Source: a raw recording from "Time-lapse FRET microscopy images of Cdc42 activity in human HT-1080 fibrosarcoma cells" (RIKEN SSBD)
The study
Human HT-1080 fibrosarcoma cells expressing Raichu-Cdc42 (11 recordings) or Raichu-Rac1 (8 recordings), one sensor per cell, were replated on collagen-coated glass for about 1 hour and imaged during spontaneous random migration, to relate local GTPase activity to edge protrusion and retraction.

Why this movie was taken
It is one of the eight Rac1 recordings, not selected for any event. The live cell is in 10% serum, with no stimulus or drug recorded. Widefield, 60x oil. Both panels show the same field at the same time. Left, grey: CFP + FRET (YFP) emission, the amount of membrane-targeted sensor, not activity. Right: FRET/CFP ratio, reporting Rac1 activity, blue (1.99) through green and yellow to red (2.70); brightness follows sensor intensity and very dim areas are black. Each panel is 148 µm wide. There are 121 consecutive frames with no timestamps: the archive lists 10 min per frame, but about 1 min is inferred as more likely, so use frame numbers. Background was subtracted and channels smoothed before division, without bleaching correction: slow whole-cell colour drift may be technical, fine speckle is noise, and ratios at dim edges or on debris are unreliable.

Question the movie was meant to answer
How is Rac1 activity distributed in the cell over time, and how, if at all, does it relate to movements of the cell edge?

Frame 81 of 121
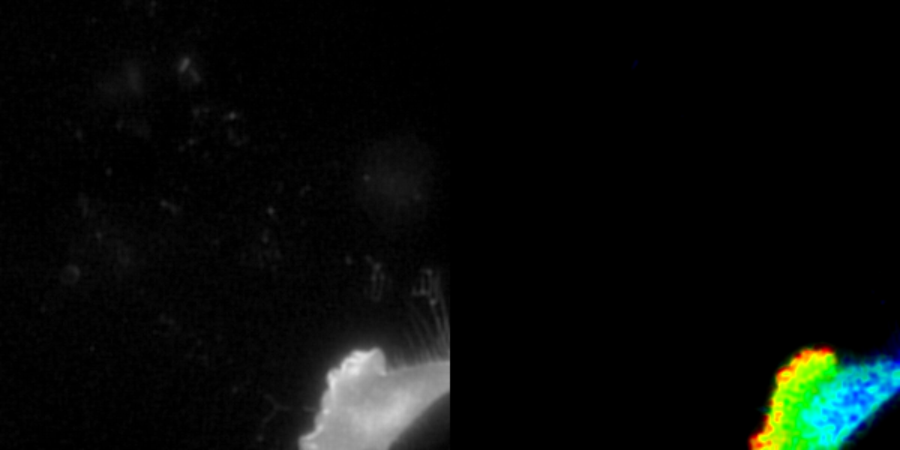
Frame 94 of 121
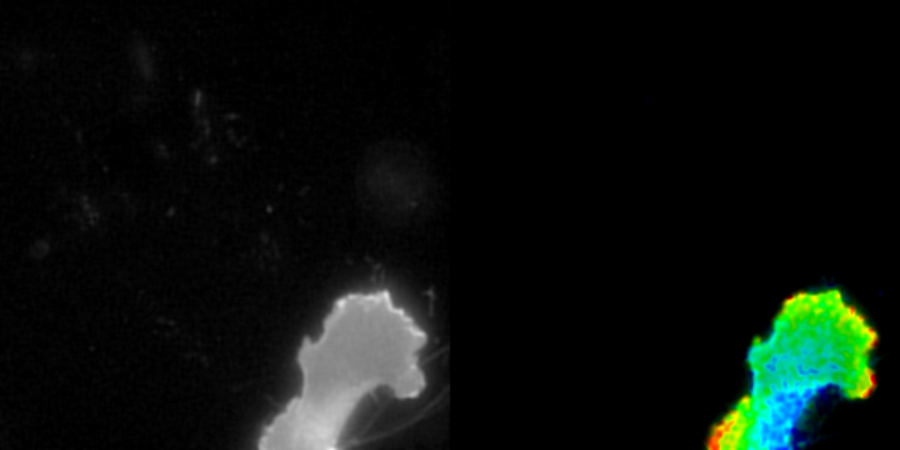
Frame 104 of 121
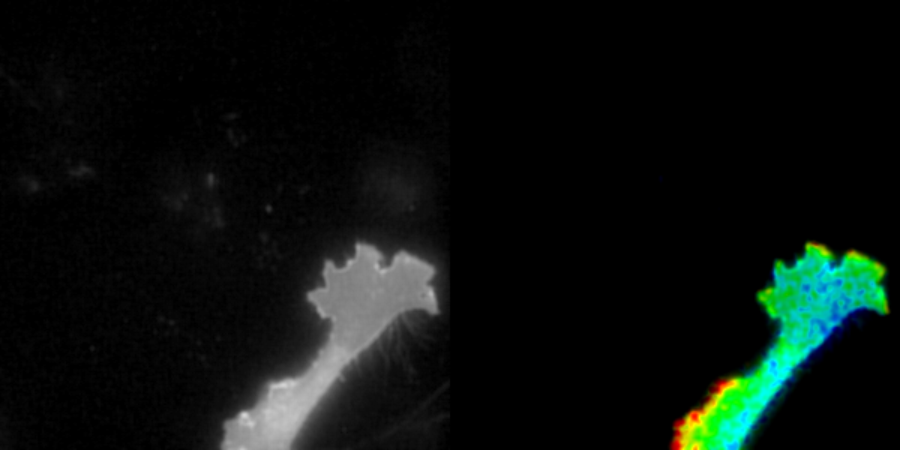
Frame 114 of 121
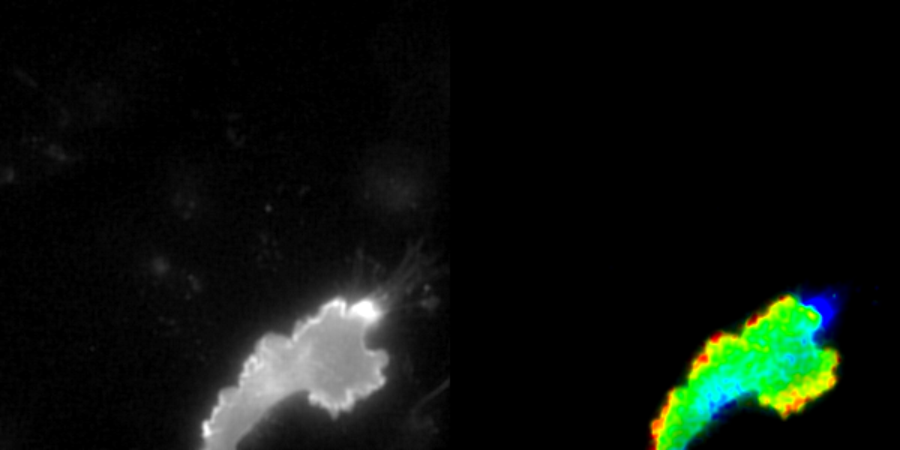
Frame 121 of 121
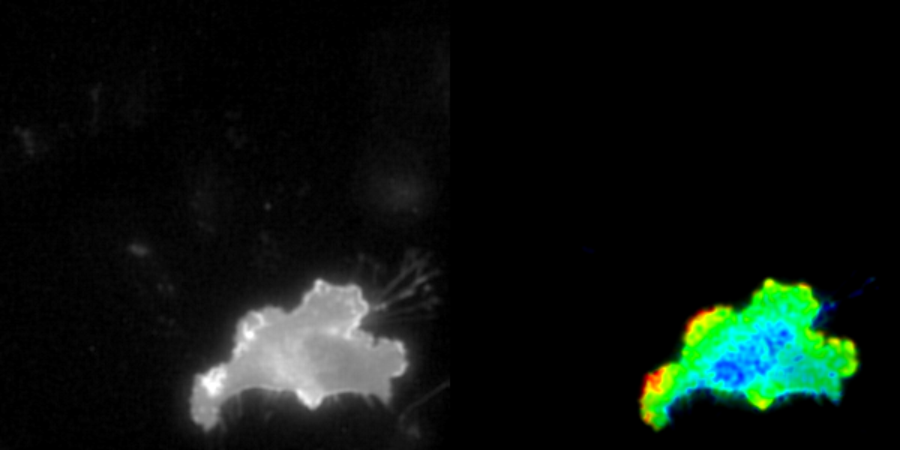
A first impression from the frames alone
A Rac1-high zone seems to travel along a tension-bearing neck and turn part of the rear into a new front. Frames: at 100 Rac1 activity is confined to a small patch at the lower front. At 103-104 the patch has lengthened along one side of the neck. By 107 high ratio fills the neck's full width while its rear margin is still nearly straight, apart from a small new lobe. By 110-114 active lobes lie on both sides and a sharp boundary separates them from the low-ratio arm. Established: tense concave margins usually behave as stable rears, and excitable Rac/actin waves are known at free edges. Inference: the activity may spread through the neck rather than arise independently there, so a stretched neck would be an excitable path between fronts. The neck also shortens and widens, so lower-front membrane carried into it could mimic spread.

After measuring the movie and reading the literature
A cell's narrow neck becomes a new front
In one stretched, crawling cancer cell, Rac1 activity rose along most of the narrow neck between two ends within about two to three frames, and both sides of the neck, including the retracting rear edge, then pushed outward; what triggered this is not known.

What is not shown comes first. The cause was not tested, tension was not measured, and the idea that a failing dome releases the neck did not survive its own test. The dome declines slowly from frame 92, but its half-fall (107.6, range 105.9-109.3) follows the neck's half-rise (105.4, range 105.1-105.7). In Rac1_cell02 one end falls before the middle rises and the other after.

What is seen: around frame 98 this HT-1080 cell is stretched between a lower front and an upper dome, joined by a neck about 12 µm wide with a concave, retracting rear margin and retraction fibres. Ten frames later the neck is rich in Rac1 activity and has lobes on both sides. Its high-ratio area rises from 12 µm² at frame 104 to 276 at 108 and 419 at 113, the later part helped by widening. Frame 107 carries a whole-cell offset that overstates the filling, but the rise outlasts it, and midline sensor brightness hardly changes.

Does activity travel from the lower front? Mostly not, with exceptions. Along the midline, half-rise times between 27 and 42 µm lie within about a frame and show no slope on two of three axes; the third gives a weak slope in the travel direction. On the rear margin the dome end tends to rise first, though this order is weak, and the part beside the lower front never rises. The front-facing margin does rise in outward order. The same cell shows a lobe advancing along that kind of margin at frames 77-86, so such spread is ordinary. One-frame sampling cannot exclude a fast wave inside the neck.

Carriage of membrane is unlikely: the bright body boundary retreats after frame 105 while activity grows, and the visible lower front loses no high-ratio area. The rear edge turns outward within about a frame of the ratio, so their order cannot be told.

Repeatability is poor. Of eight stretched-cell events picked by eye in four movies, one is clear and one partial; six show no two-sided neck front.

I therefore favour local activation over a neck segment followed by ordinary lateral spread, at about 0.55, against spread from the lower front at 0.3. The matched source paper already reports laterally spreading protrusion after Rac1 activation; front-to-rear GTPase waves (PMC7380942) and actin waves on neurite shafts (PMC5741660) are relatives. What remains is one well-resolved case of a rear margin turned into a front.

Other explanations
1. Spread from the lower-front patch (first reader). For: front-margin order over 24-48 µm, a positive midline slope on one of three axes. Against: no midline slope on the other two, rear margin not in that order, patch edge near-stationary for 99-104. At one-frame sampling a fast interior wave (more than about 10 µm/frame) cannot be excluded. About 0.3.
2. Lower-front membrane carried in. For: the bright body boundary moved up to about 43 µm by frame 105. Against: it then retreated while the zone grew; lower-front high area was unchanged (228 to 232 µm², 104 to 108), though part of that front lies off-frame; patch matching at 25 and 42 µm gave mostly 0 to ±1 µm/frame at 103-107, but matching failed at 35 µm and in the dome. About 0.05.
3. Technical (frame offset, thickness, margin blur). For: frame-107 offset real; thin regions generally read higher than the thick body here. Against: persists after 107, midline brightness steady, whole-cell mean flat at 108-113. About 0.05.
4. Protrusion first, Rac1 second. The rear edge and ratio are within one frame, so order there cannot be told; the midline rise precedes visible widening by 1-3 frames. About 0.05 as sole cause.

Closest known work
Nearest: PMC4669460 (opened, passages): same cell line and sensor; lateral spread of protrusion after Rac1 activation. Left as new: only the description of one neck whose rear edge becomes a front, with a partial second case.
PMC7380942 (opened, passages): RhoA/Rac1 waves crossing an elongated cell from front to rear (MDA-MB-231). Differs: live dynamics by RhoA FRET, Rac1 in fixed cells and model; the wave ends in rear retraction, not a new front in the middle.
PMC8942371 (opened, passages): Rac1-GTP high about 20-30 s before protrusion starts; compatible with ratio and edge reversal within one frame, but our time step is uncertain. No neck in the passages read.
PMC5741660 (opened, passages): growth-cone-like actin waves along neurite shafts at 2-3 µm/min with lamellipodia on one or both sides, and growth-cone retraction as they approach. Closest in shape. Differs: neurons, actin label, clearly travelling.
PMC4766498, PMC6413885 (abstracts only): edge Rac1 activation; cortical waves shaping protrusions.

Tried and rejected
Rejected: a single travelling boundary through the whole neck, except that front-margin spread remains; membrane carriage; thinning. Withdrawn after testing: 'dome fails first' and 'both ends fade first in cell02'. Unusable: patch matching at 35 µm and in the dome; automatic neck finder at frames 16-23 and 29-33.
Processing: raw channels were not available. Widefield sums light through depth, so height enters the ratio; display colours were inverted with a linear-hue assumption; channels were smoothed (0.64 µm) before division; margin and midline are only a few µm apart in a 12-µm neck, so some mixing is likely. These could blur midline against margins and shift half-times by a fraction of a frame, and frame-107's offset did exaggerate that frame. They do not readily produce a neck-only rise that lasts past 107 with lobes in the sensor channel. The lower front is cut by the image border, so events there are partly unseen.
Searches found no paper describing Rac1 turning a neck into a two-sided front; only titles and abstracts are searched.

